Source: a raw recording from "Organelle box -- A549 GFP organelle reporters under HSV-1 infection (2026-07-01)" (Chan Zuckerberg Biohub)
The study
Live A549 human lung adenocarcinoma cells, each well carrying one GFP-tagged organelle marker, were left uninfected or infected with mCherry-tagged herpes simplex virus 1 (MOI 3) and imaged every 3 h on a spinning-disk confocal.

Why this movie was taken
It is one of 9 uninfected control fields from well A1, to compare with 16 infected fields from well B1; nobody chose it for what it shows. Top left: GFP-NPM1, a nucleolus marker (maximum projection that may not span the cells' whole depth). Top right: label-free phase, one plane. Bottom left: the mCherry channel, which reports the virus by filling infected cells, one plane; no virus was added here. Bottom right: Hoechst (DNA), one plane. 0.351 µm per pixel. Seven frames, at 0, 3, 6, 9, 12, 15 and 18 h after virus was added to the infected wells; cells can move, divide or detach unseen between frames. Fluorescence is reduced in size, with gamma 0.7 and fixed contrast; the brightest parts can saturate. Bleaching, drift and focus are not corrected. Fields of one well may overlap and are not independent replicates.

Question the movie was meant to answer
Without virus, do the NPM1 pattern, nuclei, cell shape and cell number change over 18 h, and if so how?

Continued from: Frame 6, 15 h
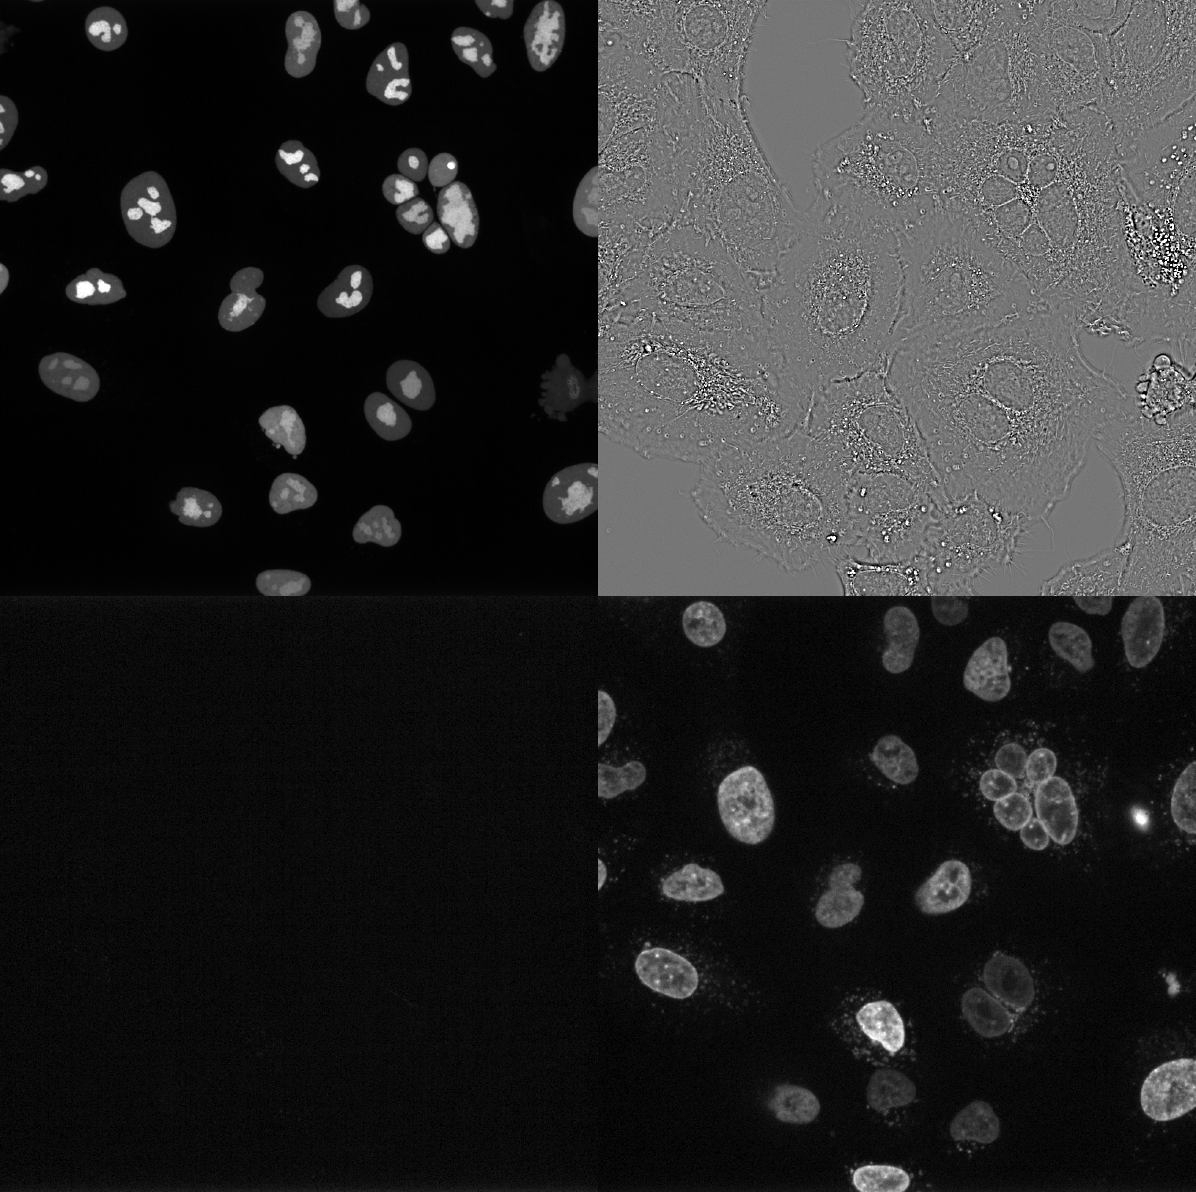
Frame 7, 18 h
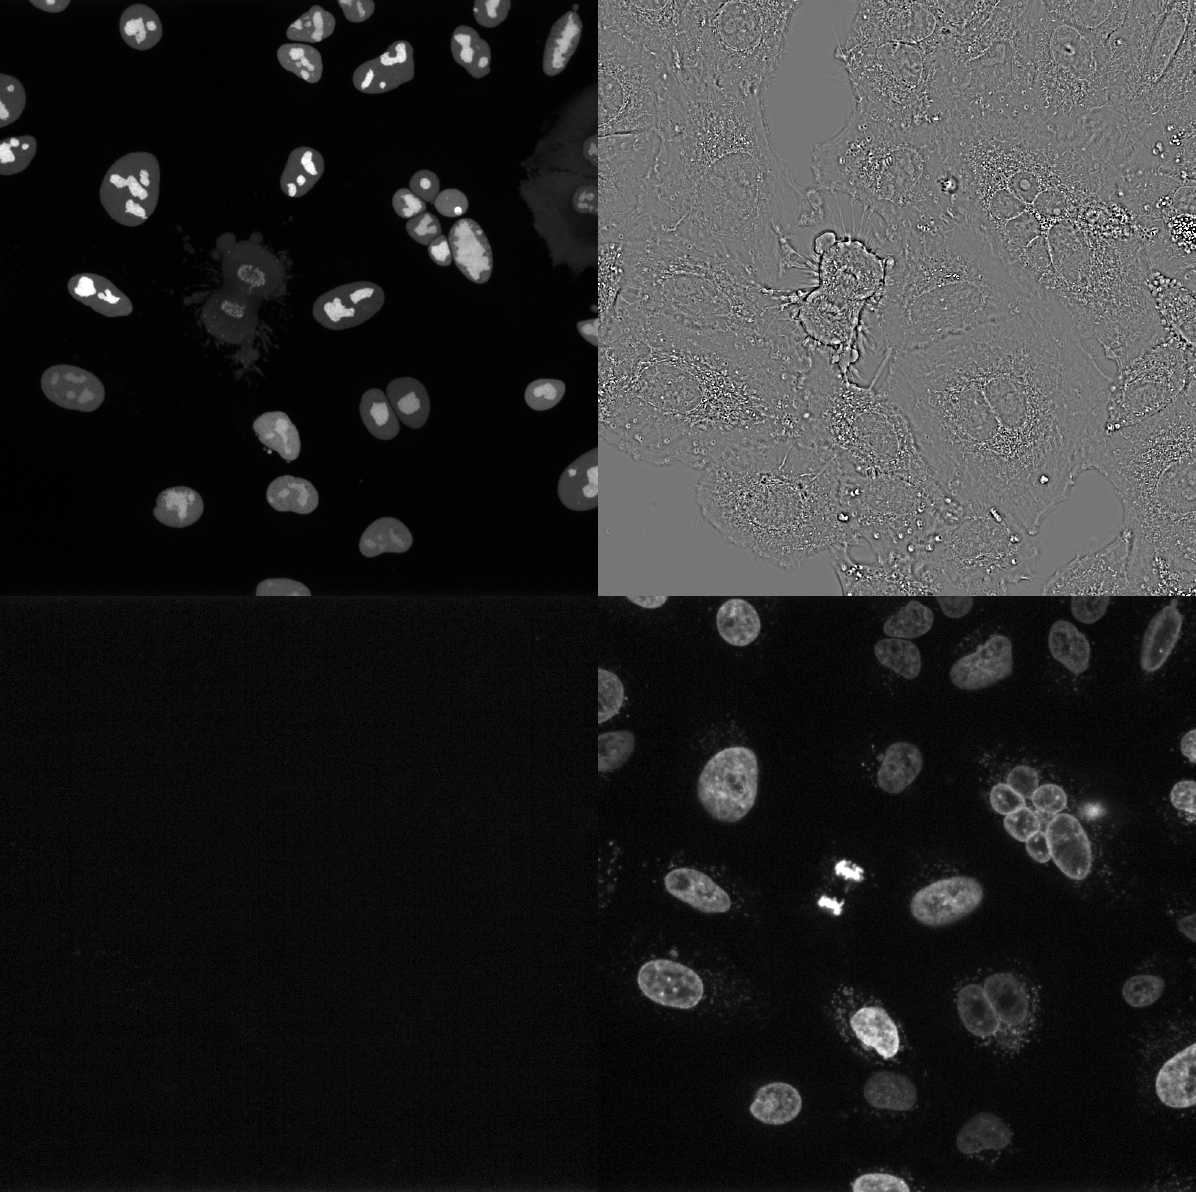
The bilobed nucleus whose NPM1 was fragmenting at 15 h has been replaced by a cell in late anaphase or telophase, so early nucleolar disassembly now looks the likeliest reading of that change. Two compact Hoechst masses lie in two joined, furrowed cell halves, still tethered by retraction fibres. NPM1 is dim in the cytoplasm but speckles around both chromosome sets, matching the perichromosomal layer known from other work (PMC4032110). The elongated upper nucleus, whose NPM1 had also dimmed, has become two smaller nuclei with bright NPM1 bodies, probably by an unseen division.

At the upper right edge, two nuclei with small NPM1 bodies replace one larger nucleus, and NPM1 still fills the spread cytoplasm on both sides of a cell border, suggesting recent mitotic exit with incomplete re-import. At the site of the blebbing late-mitotic cell, a small interphase nucleus with bright NPM1 and another just inside the edge are probably its daughters, so nucleoli can be rebuilt within 3 h.

The six-nucleus, paired-nucleus and ragged-nucleus cells persist, and mCherry stays dark. Without virus, NPM1 dispersal here is therefore mainly mitotic and reversible, while most interphase cells keep nucleoli.

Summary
These A549 cells keep GFP-NPM1 condensed in nucleoli over a dimmer nucleoplasmic pool, an arrangement known to support ribosome assembly. From 0 to 6 h, most cells crawled and turned their nuclei without losing nucleolar contrast. By 9 h, three cells had released NPM1 through the cell body and carried condensed chromosomes. A fourth had probably just divided, leaving two budded nuclei with many small NPM1 bodies. By 12 h, interphase nuclei with NPM1 bodies had replaced all three mitotic figures, and the earlier probable daughters had fewer, larger bodies, consistent with fusion. At 15 h an edge cell was probably in late division with NPM1 on its chromosomes, and NPM1 was dimming in two nuclei that were replaced by 18 h, one by a late anaphase or telophase cell and one by two probable daughters. Another edge cell with two nuclei still held cytoplasmic NPM1 at 18 h, probably during re-import. The islands spread together, narrowing the gap between them. One cell, probably dying or dead from the start, kept condensed DNA. mCherry stayed dark.

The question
The movie answers this partly. Without virus, NPM1 changes mainly with the cell cycle: it disperses in mitosis (9, 15 and 18 h) and returns to nucleoli within 3 h in cells that can be followed. Interphase nucleoli reshape but mostly persist (0–18 h). Nuclei turn, deform and keep pre-existing defects such as lobes and multiple nuclei. Cells round up to divide, then respread, and open substrate falls from roughly 31% to 9% of the field. Separately outlined NPM1-marked nuclei or chromosome sets rise from about 23 to 31, and division contributes, but cells also cross the field edges, so growth rate is uncertain. Three-hour gaps hide mitotic timing, and some sisters were not traced. One field cannot show how common these events are.

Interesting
1. Two misshapen nuclei went on to divide or probably divide. The bilobed one had NPM1 crossing its narrow neck from 0 h, so it was more likely one lobed nucleus than two; it gave way to two chromosome masses at 18 h. In it and in the elongated upper nucleus, the brightest NPM1 fell by about a quarter and a fifth between 12 and 15 h. The dimming is measured; that it marks early mitotic entry is a guess from two cells. Lamin and DNA-content labels with 5-minute imaging would test both points.

2. The six-nucleus cell kept NPM1 bodies in every nucleus and did not divide in view. Each nucleus may carry rDNA and make rRNA, although NPM1 alone does not prove either. Persistence is well supported; activity is a guess. rDNA FISH and EU labelling could test this.

3. The ragged nucleus neither died nor divided in 18 h and kept small NPM1-positive fragments beside it. Its Hoechst fell by about a third, but so did the average of the other nuclei, and its NPM1 contrast changed little after 3–6 h. This favours a lasting, tolerated defect over recovery or progressive damage. Starting saturation and focus limit the comparison. Z-stacks with γH2AX and EU labelling after imaging would test it.

